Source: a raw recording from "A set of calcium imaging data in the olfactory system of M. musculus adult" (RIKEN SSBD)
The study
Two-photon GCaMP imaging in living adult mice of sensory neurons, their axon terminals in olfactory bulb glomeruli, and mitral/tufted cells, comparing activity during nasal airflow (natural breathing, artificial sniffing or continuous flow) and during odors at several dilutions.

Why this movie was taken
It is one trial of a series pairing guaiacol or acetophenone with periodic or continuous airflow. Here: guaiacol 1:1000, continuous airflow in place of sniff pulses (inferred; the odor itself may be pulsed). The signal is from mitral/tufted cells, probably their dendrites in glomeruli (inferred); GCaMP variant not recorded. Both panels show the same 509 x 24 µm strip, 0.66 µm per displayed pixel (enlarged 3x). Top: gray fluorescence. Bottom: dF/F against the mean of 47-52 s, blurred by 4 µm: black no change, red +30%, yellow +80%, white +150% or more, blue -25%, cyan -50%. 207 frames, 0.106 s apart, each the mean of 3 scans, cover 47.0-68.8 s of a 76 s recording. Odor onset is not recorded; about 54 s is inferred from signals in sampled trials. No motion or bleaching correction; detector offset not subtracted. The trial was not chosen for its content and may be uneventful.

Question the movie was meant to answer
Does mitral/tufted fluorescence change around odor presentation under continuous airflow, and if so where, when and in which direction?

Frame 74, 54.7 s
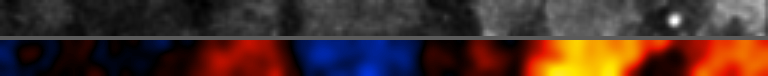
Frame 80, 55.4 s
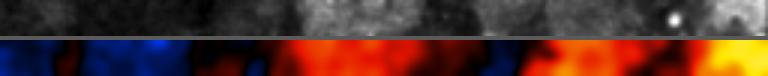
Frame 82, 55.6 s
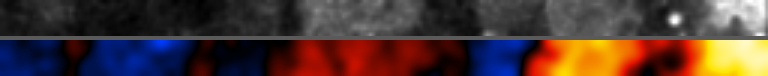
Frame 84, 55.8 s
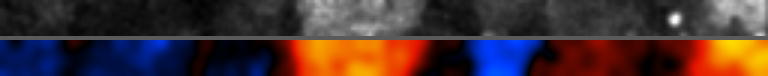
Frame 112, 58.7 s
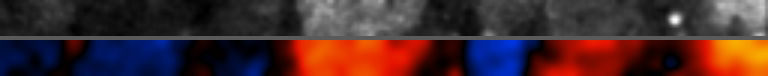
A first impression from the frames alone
Central tufts lose their troughs when the antiphase rhythm stops and hold a plateau at the former peak height. Seen: the central patch oscillates in antiphase to the two rhythmic sites. Its troughs disappear at about 60.4 s, when their waves end. It then holds about 45-55% above baseline and takes seconds to fall, while the driven sites are nearly quiet within about one cycle. Established: indicator decay alone should not hold calcium at peak height for over a second, and interneurons driven by active glomeruli can inhibit other glomeruli. Inference: a steady excitatory drive or persistent dendritic firing may be carved into troughs by pulsed lateral inhibition, so stopping the pulses unmasks the drive. Lingering odor on a high-affinity receptor, combined with a phase delay, is the main rival. It explains the seconds-long tail well but the immediate loss of troughs less naturally.

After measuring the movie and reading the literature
Hidden steady drive appears when odor pulses stop
In a mouse smelling pulses of guaiacol, one brain relay unit dimmed at all 20 pulses of two trials while its neighbours lit up, and when the pulses ended it stayed bright for about five seconds, as if a steady signal had been cut into by each pulse; what does the cutting is untested.

What is untested comes first: no movie opened here shows the sensory terminals of this glomerulus, inhibition was not blocked, and odor was not measured. The rhythm and the plateau are seen; their cause is inferred.

Under continuous airflow, guaiacol pulses about every 0.6 s drive two sites on the right of this strip of olfactory bulb glomeruli. The large central glomerulus brightens overall but dims on every pulse: 10 of 10 in this movie and 10 of 10 in its replicate. When the pulses end, the dips end. It holds about 0.81 (gray-panel dF/F), against earlier peaks of 0.77 and troughs of 0.28, and takes until 65.6 s to fall by half. The replicate gives 0.71, 0.66 and 0.20. The nearest driven site is at baseline at once; the strip's end decays more slowly.

With acetophenone the pattern is absent in 2 of 2 movies. With periodic airflow, guaiacol gives a related rise at odor end, 0.20 to 0.63, but the dips usually lead the driven peaks.

Could the glomerulus simply be excited late in each cycle? In both continuous-airflow trials it first falls by about 0.3 as its neighbours rise, deeper than all 65 pre-odor windows. A constant drive minus the neighbours' signal, fitted only during the pulses, predicts 0.96 and 0.82 afterwards; 0.81 and 0.71 were seen. Late excitation predicts 0.20 and 0.06. Against this, neither model predicts the periodic-airflow trial, where the first underpredicts (0.37 against 0.62), and a suppression almost one cycle late does as well at offset. The description is therefore limited to the two continuous-airflow trials.

Inhibition between glomeruli, the first reader's idea, would fit. So would pulse-by-pulse suppression of the sensory input: glutamate imaging elsewhere found suppressed mitral/tufted signals usually accompanied by reduced glutamate (PMC8059884). The lasting drive may be lingering odor, persistent firing or an off response; a left patch also steps up after guaiacol.

Averaging three scans per 0.106 s frame blurs timing but leaves over five frames per cycle, so it should not invert a rhythm. Only 8 of 51 columns are antiphase, which argues against a detector effect or the colour map; motion is small. The excerpt ends at 68.8 s, after the fall, and clipped black inflates percentages.

The nearest opened paper, PMC8059884, has suppressive, tonic and slowly returning drive. What is left as new is their combination, in one glomerulus and presumably one mouse. The likely source paper and two close papers could not be read. Imaging sensory terminals with the same pulses would decide it.

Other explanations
1. Delayed (late-phase) excitation with no suppression. For: 0.3 s lag gives r = 0.89-0.91; in 96 it fits the odor period better than the suppression model. Against: fails offset prediction in 94, 93 and 96 and does not explain the first dip. About 10% alone; delayed excitation plus a separate off response is not excluded.
2. Suppression at the sensory input (receptor neurons inhibited by each pulse, or release cut). For: suppressive mitral/tufted signals were nearly always accompanied by reduced glutamate in PMC8059884. Against: nothing here excludes it. About 35-40%.
3. Lingering guaiacol on a sensitive receptor as the drive. For: the tail lasts about as long with periodic airflow. It explains the plateau but still needs a source of troughs; compatible with the main account.
4. Off response/rebound. For: the left patch L3 also steps up after odor (-0.03 to 0.20 in 94; -0.13 to 0.48 in 96), and in 94 no R1-linked model with a high fit explains it. Against: C is already this bright between pulses; only about +0.1 follows its acetophenone suppression. About 15%.
5. Motion, focus, scattered light, detector effects, indicator decay. Against: only 8 of 51 columns are antiphase, other dark columns are not; falls within cycles are fast. Under 3%.

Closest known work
Nearest opened: PMC8059884 (passages read). Same: mitral/tufted glomeruli with suppressive, tonic and prolonged glutamate drive that returns slowly after odor. Differs: suppression mostly presynaptic; the passages show no antiphase cycle with unmasking at offset. Left as new: that combination, in one glomerulus. Others, passages read: PMC6597857, inhalation-linked suppression in 9% of mitral and 2% of tufted responses and prolonged excitation, no plateau released at offset. PMC3578271, OFF responses in 3% of responding juxtaglomerular cells and 2% of glomerular regions, transient. PMC4219419, occasional mitral off responses, none in almost 1000 external tufted cell-odor pairs. PMC8127944, plume tracking, cites rebound, leaves offset dynamics out of its correlations. Not openable: Patterson 2013 afterimage paper (PMC3761593), Economo 2016 on selective inhibition among glomeruli (PMC6474342), Diaz-Quesada 2018 (PMC5830510); the first two are the nearest leads by title.

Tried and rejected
The suppression model failed in 96 (R2 0.48; predicted 0.37, observed 0.62), and the 2-frame delayed model failed there at offset. Lag scan: lags 0 and 5 predict the plateau in both trials; lags 2 and 3 do not; lag 1 lands near it (0.63, 0.65) only through its constant, with R2 0.25-0.27. Lag-4 fits are poor or unstable in 94 and 93 (R2 at most 0.32), and one lands near the plateau. An unconstrained five-lag fit predicts 0.78 and 0.83 but mixes signs. On other patches the same-frame model reproduces the strip's end (0.24 predicted and observed in 94; 0.18 v 0.19 in 93) but misses L3 in 93 (0.01 v 0.14) and misses the recovery of L2 (-0.27 v -0.11; -0.31 v -0.11). Black-level offset of 0.03 changes sizes, not the verdict. Deconvolution: with an assumed 0.1 s decay the plateau is near the top of the in-odor range, with 0.3 s or more it falls well below, so equal height does not prove equal drive. The first dip does not clear pre-odor variation in 96 (-0.265 v -0.246). Acetophenone as a pure-inhibition reference failed: C follows the driven sites there, possibly through scattered light.

